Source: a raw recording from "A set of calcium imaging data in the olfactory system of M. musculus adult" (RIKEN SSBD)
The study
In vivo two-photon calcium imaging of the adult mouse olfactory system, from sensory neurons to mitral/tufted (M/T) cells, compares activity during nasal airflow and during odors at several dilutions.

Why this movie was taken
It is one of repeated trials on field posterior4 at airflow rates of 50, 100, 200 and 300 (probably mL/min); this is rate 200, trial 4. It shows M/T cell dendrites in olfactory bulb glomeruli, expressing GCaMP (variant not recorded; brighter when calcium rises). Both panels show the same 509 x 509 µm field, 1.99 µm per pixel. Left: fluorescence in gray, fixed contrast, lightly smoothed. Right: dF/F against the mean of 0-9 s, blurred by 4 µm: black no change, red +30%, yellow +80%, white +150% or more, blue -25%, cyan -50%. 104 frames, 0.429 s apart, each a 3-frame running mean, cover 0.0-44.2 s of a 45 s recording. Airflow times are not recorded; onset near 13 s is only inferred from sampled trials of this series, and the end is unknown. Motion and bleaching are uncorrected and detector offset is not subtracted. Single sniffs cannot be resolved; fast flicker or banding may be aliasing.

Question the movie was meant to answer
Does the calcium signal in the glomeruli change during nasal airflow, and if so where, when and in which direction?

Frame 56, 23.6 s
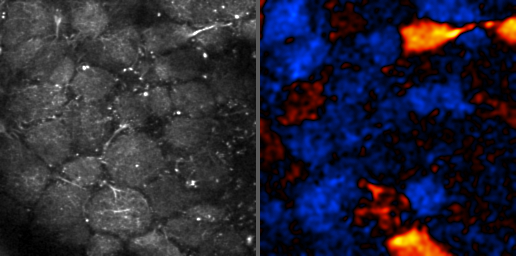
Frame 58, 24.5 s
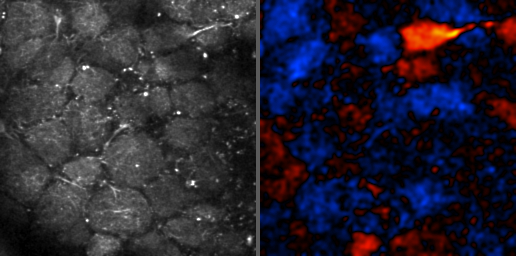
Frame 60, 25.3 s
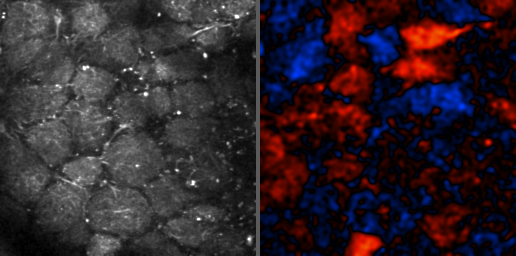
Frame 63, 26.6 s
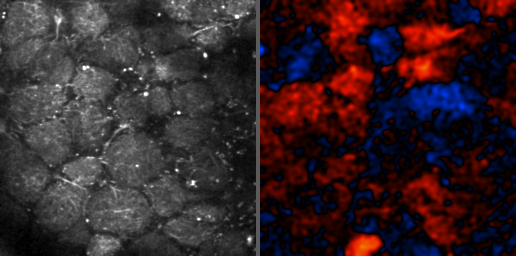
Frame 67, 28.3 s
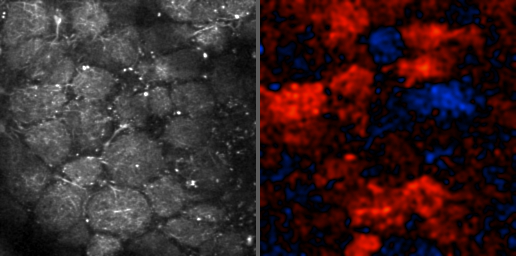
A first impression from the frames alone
Two glomeruli respond selectively when airflow apparently ends. Neither tuft is clearly excited during airflow, yet both rise around the collapse of the strongest response; the bottom-edge one reaches about +44% and then fades. The lower-margin tuft nearby stays at baseline, so spill-over of fluorescence is unlikely. The notes report the same timing in the compared trials. The cause could be release from inhibition or a true off-response of sensory neurons to pressure or flow change.

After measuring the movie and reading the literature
Two smell-map spots brighten when airflow apparently stops
In one imaged patch of a living mouse's olfactory bulb, two small clusters of nerve-cell branches that are quiet or dimmed during nasal airflow brighten at the moment the flow apparently stops, in 6 of 6 recordings at four flow rates, as part of a weaker brightening across many other spots.

What could not be tested comes first: valve times are not recorded, airflow duration never varies, no no-airflow control is listed, and there is no sensory-axon or breathing signal. 'Airflow end' is therefore inferred, and the cause is open.

The brightening itself is secure. In this movie the bottom-edge glomerulus sits at -18% late in airflow, rises to +59% with half-rise at 24.2 s, and halves by 28.7 s; the one below the upper-right responder goes from -6% to +49%, half-rise 24.5 s. In 6 of 6 movies at rates 50, 100, 200 and 300 the step is 0.65-0.96 in the first and 0.41-0.60 in the second, against at most 0.14 and 0.11 for the same measure before airflow. Regions were chosen in the main movie and tested unchanged elsewhere. Motion is under half a pixel, and the bright neighbour falls while the tuft rises. The three-frame average blurs latency but cannot make a step lasting seconds.

Half-rise is 24.12-24.27 s in the bottom-edge tuft in all six. In 2 of 2 movies at 50 and 100, the strong neighbour is back near baseline by 17.2 s, yet the step keeps its time; in 4 of 4 at 200 and 300 that neighbour collapses near 24 s. So the step does not depend on the neighbour's collapse, and some field-wide event happens then. A delay timed from onset is less likely, not excluded.

The wording needs narrowing. These two are not selective: 79-110 of 256 tissue tiles step up by more than 0.15, 52 of them in all six movies; the two are among the largest. And the bottom-edge tuft is suppressed during airflow in the four 200 and 300 trials, so 'neither is excited' hides a dip.

Release from inhibition is the leading mechanism by precedent: OFF responses in 2% of 91 responding glomerular regions and rebound in 4 of 7 inhibited neurons to odour (PMC3578271). But larger dips did not give larger overshoots in either glomerulus, in dF/F or absolute fluorescence, and at rate 50 the bottom-edge tuft overshoots from baseline. Against reading this as direct off-drive: that trial has a low baseline, late fluctuations up to +40%, and its absolute peak is not the largest; the other tuft is smallest there. Six trials of mixed rates cannot decide.

What remains as new is a reproducible M/T case after airflow, in one field. The probable source, Iwata 2017 (cited), and Wu 2017 could not be read and may already show it.

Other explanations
(a) Release from inhibition or post-inhibitory rebound, about 45%: for, suppression in 4 of 4 movies at 200/300 in BE and rebound firing in PMC3578271; against, no scaling with suppression, no net BE suppression at 50. (b) Direct sensory-neuron off-drive to flow or pressure decrease, or a valve/residual-odour transient, about 20%: for, BE at 50 rises from baseline; against, UR2 is smallest at 50 where it is most suppressed, and there are no axon data. (c) Altered breathing or resumed nasal flow at closure acting on adapted input, about 20%: for, the rise is broad (79-110 of 256 tiles); untested, respiration not recorded and sniffs unresolved. (d) A delayed response timed from onset, about 10%: not excluded, because duration never varies; LM collapse near 24 s in 4 of 4 movies at 200/300 favours an external event. (e) Artefact, under 5%: see tried_and_rejected.

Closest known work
Nearest opened: PMC3578271 (passages read). Mouse juxtaglomerular cells and glomerular regions, two-photon calcium: OFF responses to odour, shown to follow offset with three durations; 2% of 91 responding glomerular regions OFF, 11% inhibited; 4 of 7 inhibited neurons rebounded above baseline. Same: calcium rise at offset in glomerular regions, rebound after suppression. Left as new here: the stimulus is airflow, the signal is M/T GCaMP, and it repeats in 6 of 6 movies over four rates; but offset is inferred here and proven there. Others opened in passages: PMC6397952, a subset of M/T cells reports odour decrements at constant flow; PMC8059884, M/T suppression nearly always accompanies reduced glutamate input, so suppression may be presynaptic; PMC12506969, airflow activates the bulb broadly, no glomerular offset result in the passages; PMC8127944, plume responses with offset excluded; PMC11908152, nothing on offset found. PMC6596515, Wu 2017, airflow maps: not in the open collection, unread.

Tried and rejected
Spill-over from LM: rejected (opposite direction). Spill from the large glomerulus BC above BE hiding suppression at 50: not supported (BE top -0.04, bottom -0.01 while BC is +0.65), but the gap between them is +0.17, so not fully excluded. Motion: rejected (at most 0.5 px). Averaging: each frame is a 3-frame mean, which spreads a step over about 0.9 s, so frame-level latency and the BE/LM lag of about 0.5 s are not interpretable, but it cannot create a step lasting several seconds. Projection: single plane, no projection. Display: gray gamma inverted, black level unknown, so percentages are approximate; about 0.1% of main-movie pixels at maximum. ROI choice: BE and UR2 were picked from the main movie and then tested unchanged, after shift only, in five others. Baseline denominator: part of the large BE dF/F at 50 comes from low F0 (0.173 versus 0.20-0.25); the absolute peak 0.163 is second largest, 0.196 at 300 is largest. Rebound scaling: not found. Ten searches found no printed airflow-offset glomerular response; the two most relevant papers are closed.

